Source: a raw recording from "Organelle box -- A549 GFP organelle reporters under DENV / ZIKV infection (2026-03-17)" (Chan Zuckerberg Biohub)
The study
Live A549 human lung adenocarcinoma cells, each well carrying one GFP-tagged organelle marker (NPM1, H2BC21, ACTB, SLC3A2 or G3BP1), are imaged in 3D every 6 h on a spinning-disk confocal, in two uninfected wells, a Dengue-infected well and a Zika-infected well.

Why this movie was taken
It is one of 8 ACTB fields from the Zika well, D3, in a collection made to follow organelle markers over time with and without virus; it was not chosen for what it shows. Comparison fields: Dengue (C3), uninfected (A3, B3). Left: GFP-tagged ACTB, marking the actin cytoskeleton, as a maximum projection that may not span the whole cell depth; gamma 0.7, fixed contrast, brightest parts can saturate. Right: label-free phase reconstructed from brightfield, one plane. Scale 0.353 µm per pixel. Five frames, at 0, 6, 12, 18 and 24 h after the first; filming began a few hours after virus was added (exact delay and dose not given). No channel reports which cells are infected. Cells can move, divide or detach unseen between frames; bleaching, drift and focus are uncorrected; fields of one well may overlap and are not independent replicates.

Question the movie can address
Over 24 h in a Zika-exposed well, do the actin signal, cell shape or cell number change, and does any change differ from that in uninfected wells?

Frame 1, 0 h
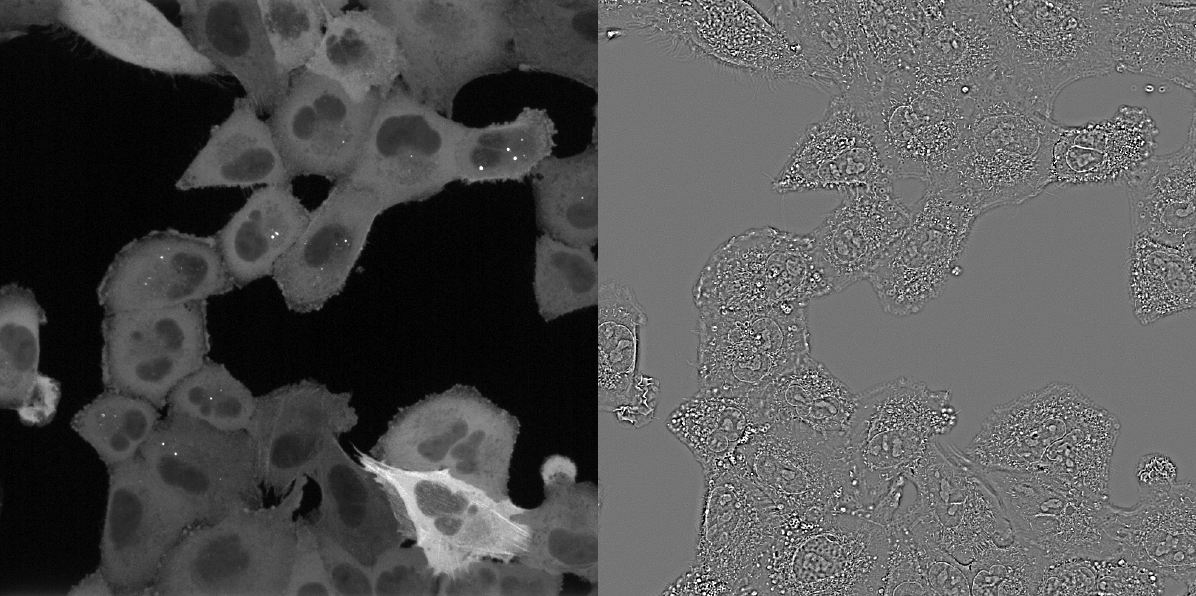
These A549 cells, a lung carcinoma line of epithelial origin, grow as a loose sheet whose shape, adhesion and crawling depend on actin. Monomers constantly exchange with filaments: branched networks push out lamellipodia and ruffles, while contractile bundles pull against adhesions. The tagged ACTB reports both pools, so a diffuse cytoplasmic signal probably combines monomers with filaments too fine to resolve. In other studies, Zika enters by endocytosis, replicates on remodelled ER and rearranges the cytoskeleton, sometimes killing the cell; the movie asks whether such changes appear here over 24 h.

At this first time point, already hours after virus addition, most cells are spread and attached, forming connected islands around open spaces. Their free edges carry small ruffles and spiky protrusions, suggesting active cortical actin. ACTB is mostly diffuse and lower in the nuclei, several of which are lobed or multiple. One cell is far brighter, with clear stress fibres, probably from higher tagged-actin expression as well as bundling. Several others hold compact ACTB puncta, perhaps aggregates or vesicle-associated actin. A small rounded cell or protrusion at an island margin could be dividing, detaching or blebbing. Without an infection marker or the uninfected fields, none of these features can be assigned to Zika; they form the baseline.

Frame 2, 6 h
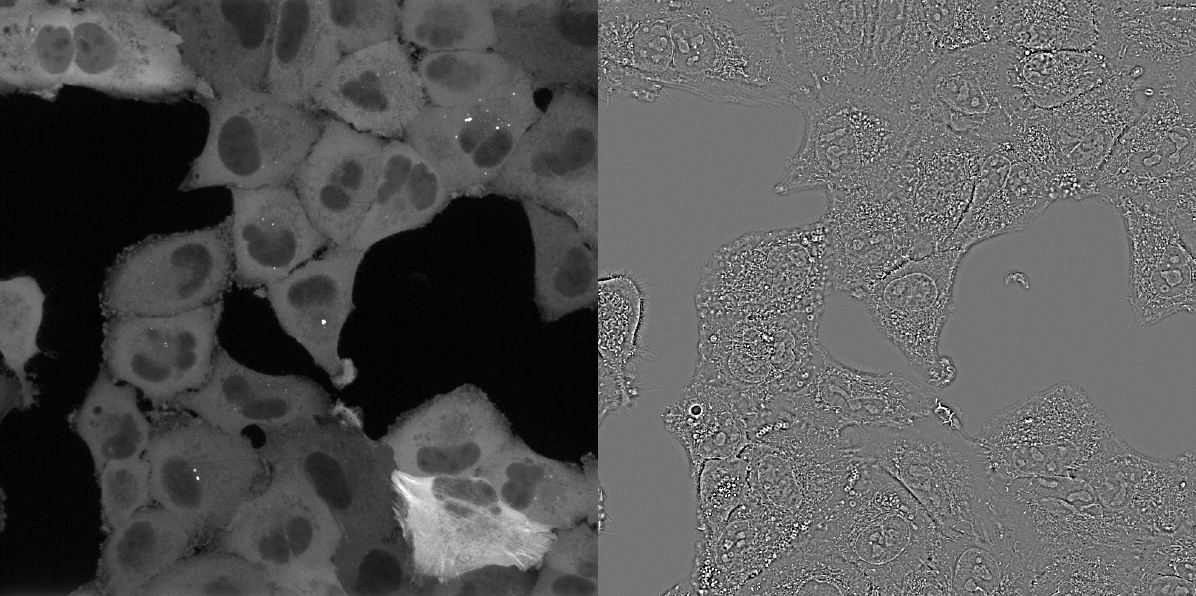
The sheet is spreading into open space while staying attached: cells cover about 69% of the field, up from 61%, as the upper cells spread and pack together, closing small gaps between them. Where a cell had a blunt free edge, a tapered process with a ruffled, ACTB-rich tip now reaches about 30 µm farther, facing a ruffle on the lower cells. If this is the same cell, it is more likely protruding than trailing a tail. It begins to wall off the space beside the pair of cells on the left edge. The triangular cell has broadened against its neighbours. This fits ordinary crawling, with branched actin extending edges and actomyosin pulling on contacts. The left-edge pair barely moves, but the upper cell's fairly continuous ruffled rim is now beaded, perhaps because lamellipodial activity has given way to small protrusions.

The brightest cell has lost its long pointed extension but covers about the same area and keeps its stress fibres, suggesting remodelling rather than actin collapse. ACTB puncta persist in several cells. The small rounded body is gone; respreading, departure and detachment all remain possible. Cells show no widespread rounding or loss, so no cytopathic effect is evident here, though infection cannot be excluded.

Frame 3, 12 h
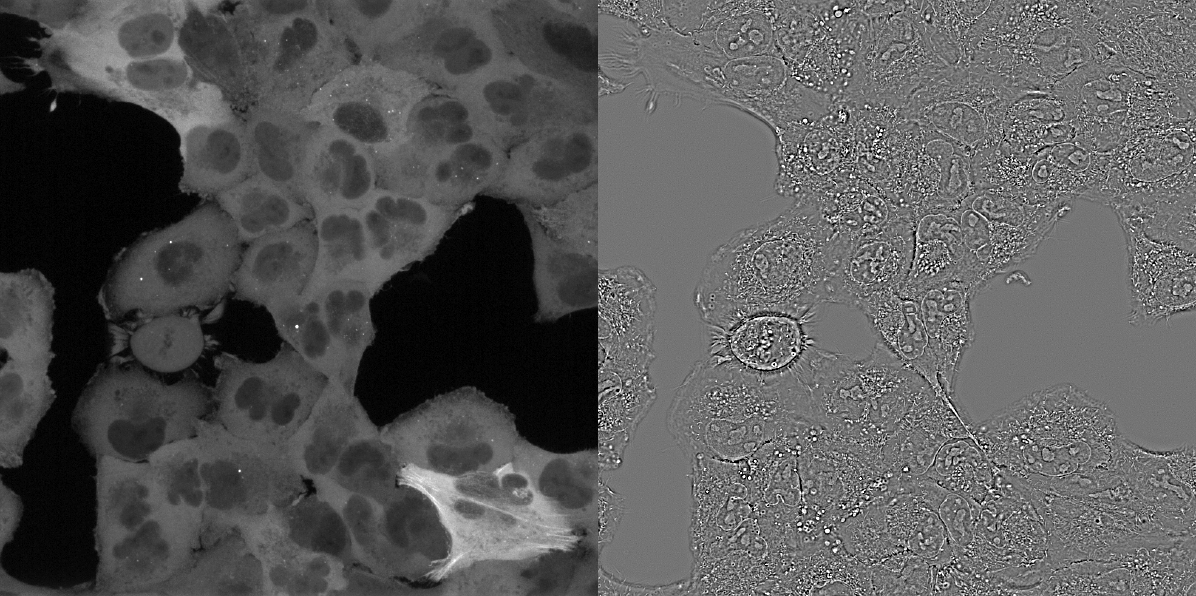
Cells are still cycling in this Zika-exposed well. A cell at the position of the lower left-edge cell, probably the same one, has rounded into mitosis; at 6 h that cell held two large nuclear bodies, so multinucleate or deeply lobed cells may still enter division here. Its nuclear outline is gone, ACTB fills the interior, and a narrow, irregular central zone excludes it, as condensed chromosomes near metaphase would. In mitosis generally, cortical actomyosin and osmotic pressure round the cell [PMC7423972] while adhesions partly disassemble; here, radiating retraction fibres keep it anchored. These features argue against death.

The site of the tapered cell now holds two nuclear groups in what look like adjacent cells, only one with the bright punctum. Division is plausible, but a neighbour could have moved in. Below them, the process has reached the lower cells and bridges the former opening, leaving a small enclosed gap beside the mitotic cell.

The bright upper-left cell, with two nuclei in one outline, has shifted toward the island, with spiky fibres at its far end suggesting rear retraction. The brightest cell keeps its stress fibres, now along concave, apparently tensioned edges. Most cells remain spread, with no widespread actin loss; infection status is still unknown.

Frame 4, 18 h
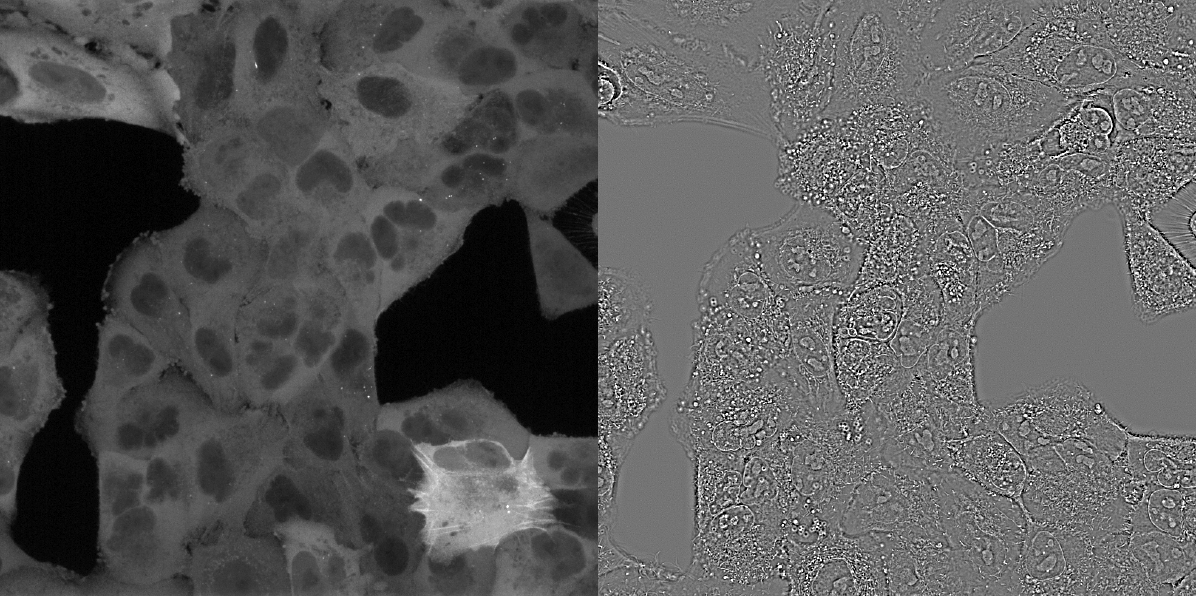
The sheet is knitting together along its left margin, apparently after the rounded mitotic cell completed division. That cell and the small gap beside it are gone. Several nuclei lie in spread, touching cells where it stood, more than its two neighbours had, so daughters probably respread there, though they cannot be singled out. In other cells, retraction fibres preserve a memory of the interphase shape that guides division [PMC7614879]. The thin bridge to the lower cells has been absorbed, and the margin facing the central opening is now smooth, as expected if an actin cable or shared tension pulls it taut. Cells now cover about 79% of the field, up from 74%.

Two bright cells, parted by a dark seam, now occupy the upper left, and the nearer one has a single elongated nucleus. The earlier two-nucleus outline may have been two cells, or others may have arrived, so its direction of travel cannot be read. The brightest cell is shorter and fringed with spikes but keeps its bundles and its area, suggesting it changed shape rather than collapsed. At the right edge, a partly visible rounded cell with radiating fibres may be another mitosis. A refractile, compact cell at upper right still has nuclear outlines and nucleoli, so it is squeezed, rounding or dying rather than in mid-mitosis. Diffuse ACTB is about 8% dimmer than at 12 h; uninfected fields dim by 2–8% over the same interval, so no viral cause is needed. Widespread cell loss is still absent.

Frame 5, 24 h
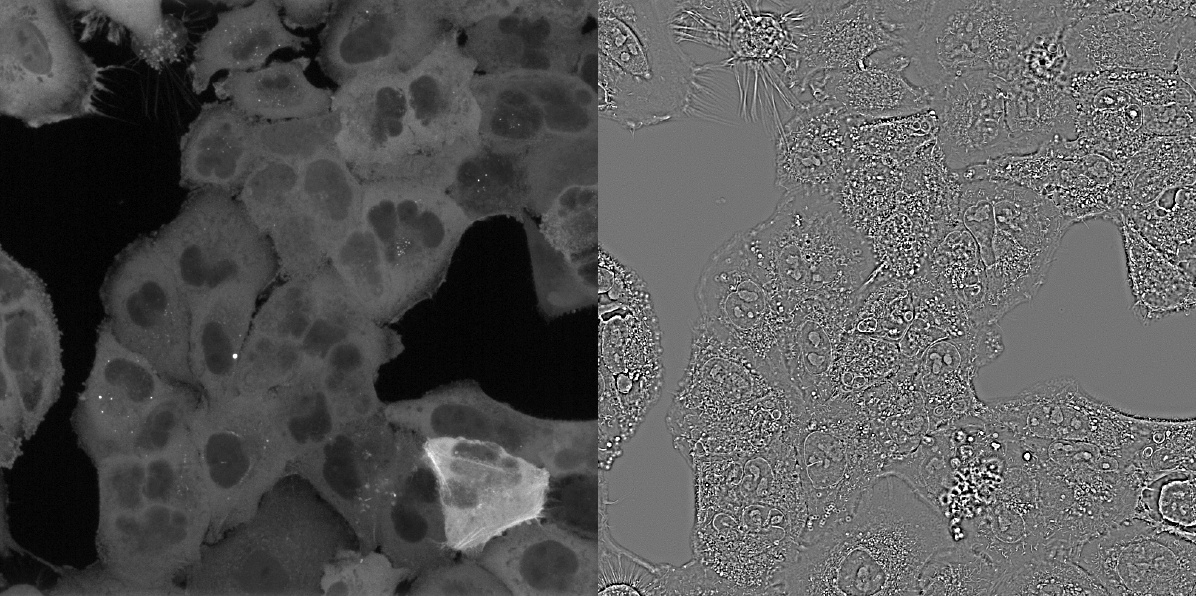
The sheet stops gaining ground and loosens locally at its upper left while most cells stay spread: cells cover 78% of the field, against 79% at 18 h. A bright upper-left cell, perhaps one of the two seen earlier, now lies farther from the island, with ACTB-rich spikes facing the opened space, consistent with rear retraction from old adhesions. Beside it, a compact, rough-surfaced cell rich in ACTB puncta trails long radiating fibres; it could be mitotic or dying. Narrow gaps open between nearby cells, and the formerly taut margin of the central opening has a ruffled protrusion, so its tension has probably relaxed locally.

Two clusters of refractile, granular bodies in phase suggest cell death, perhaps apoptotic fragments or shed debris. The upper one lies about 25 µm from the compact cell seen at 18 h, but that site still holds a cell with clear nucleoli, so the link is weak. At the right edge, spread cells replace the rounded one, consistent with completed mitosis. The brightest cell has lost most spikes and about 30% of its area but keeps edge bundles, suggesting retraction.

Diffuse ACTB falls about another 5%, within the 0–7% fall of uninfected fields over these hours, so bleaching, thinning or focus could explain it; actin does not collapse. Uninfected fields also contain refractile, rounded and compact cells, so possible deaths here cannot be assigned to Zika.

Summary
A549 cells hold a sheet together through neighbour contacts, while ACTB exchanges between a diffuse pool and edge protrusions, retraction fibres and stress fibres. At 0 h, loose islands surround open gaps and cover 61% of the field. By 6 h the upper cells have spread and packed, and a tapered, ruffle-tipped process advances toward the lower cells. At 12 h it bridges to them, and a left-margin cell has rounded, apparently in mitosis, anchored by retraction fibres. By 18 h spread cells fill that site and the adjoining gap, consistent with division, respreading and inward crawling; cell arrival may have contributed. The margin of the central opening is then smooth, probably under tension. At 24 h it has a local protrusion, narrow gaps open at upper left, and a compact cell there trails long fibres. Refractile, granular clusters suggest one or more deaths. The brightest cell, if the same one throughout, changes shape at nearly constant area until 18 h, then covers about 30% less, keeping its actin bundles. Coverage rises to 79% by 18 h and then stalls, so spreading and probable proliferation outweigh visible loss over the day.

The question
Partly. Cell shape and arrangement change clearly: packing from 0 to 6 h, probable mitotic rounding at 12 h, gap closure by 18 h and local loosening at 24 h. More nuclei are visible later, suggesting more cells, but migration and multilobed nuclei prevent a reliable count. Diffuse ACTB is about 9% lower at 24 h than at 0 h, after a small rise at 6 h; four uninfected fields, two from each control well, fall by 3–17%, so this dimming is not distinctive. Actin does not collapse. Stress-fibre-rich bright cells, ACTB puncta, lobed nuclei, rounded mitotic-looking cells and refractile or compact cells also occur in uninfected fields. The one possible difference is the late stall in coverage (Interesting, 3). No clear Zika effect on actin or shape is shown; with few fields, unequal starting density and no infection marker, a subtle or delayed effect cannot be excluded. In another study, wild-type A549 confluency was unaffected by low-dose Zika for six days, apparently because RIG-I signalling protects the cells [PMC7349056].

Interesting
1. Many nuclei are notched or kidney-shaped. In other studies, the Zika assembly compartment beside the nucleus distorts it into a bean shape by 24 h after infection [PMC8699624], and replication vesicles cluster on one side of the nucleus in A549 cells [PMC13288479]. An approximate segmentation finds clearly indented nuclei rising from roughly half to nearly three quarters at 12–18 h, then back to half; uninfected fields range from about a quarter to seven tenths and already include many. A line-specific or crowding trait is more likely; confidence in a viral link is low. Score nuclear shape at matched density in all wells, with staining for viral envelope or double-stranded RNA and lamin.

2. The lower granular cluster at 24 h lies over a cell region with small ACTB puncta but no bright ACTB mass. It may be death fragments that lost soluble actin, resting on or engulfed by neighbours. Death is moderately likely, engulfment a guess. Test with faster 3D imaging, caspase and membrane-integrity dyes, and a membrane label.

3. Coverage stalls from 18 to 24 h with open space left here (79 to 78%) and in a second field of the same Zika well (87 to 86%), while four uninfected fields still gain 7–16 points, including those at 73–79% at 18 h. Slower spreading or division during infection is possible, but the Zika fields began denser (61–67% against 43–51%) and share one well, so confidence is low. Test with replicate wells seeded to equal density, tracked nuclei and an infection marker.

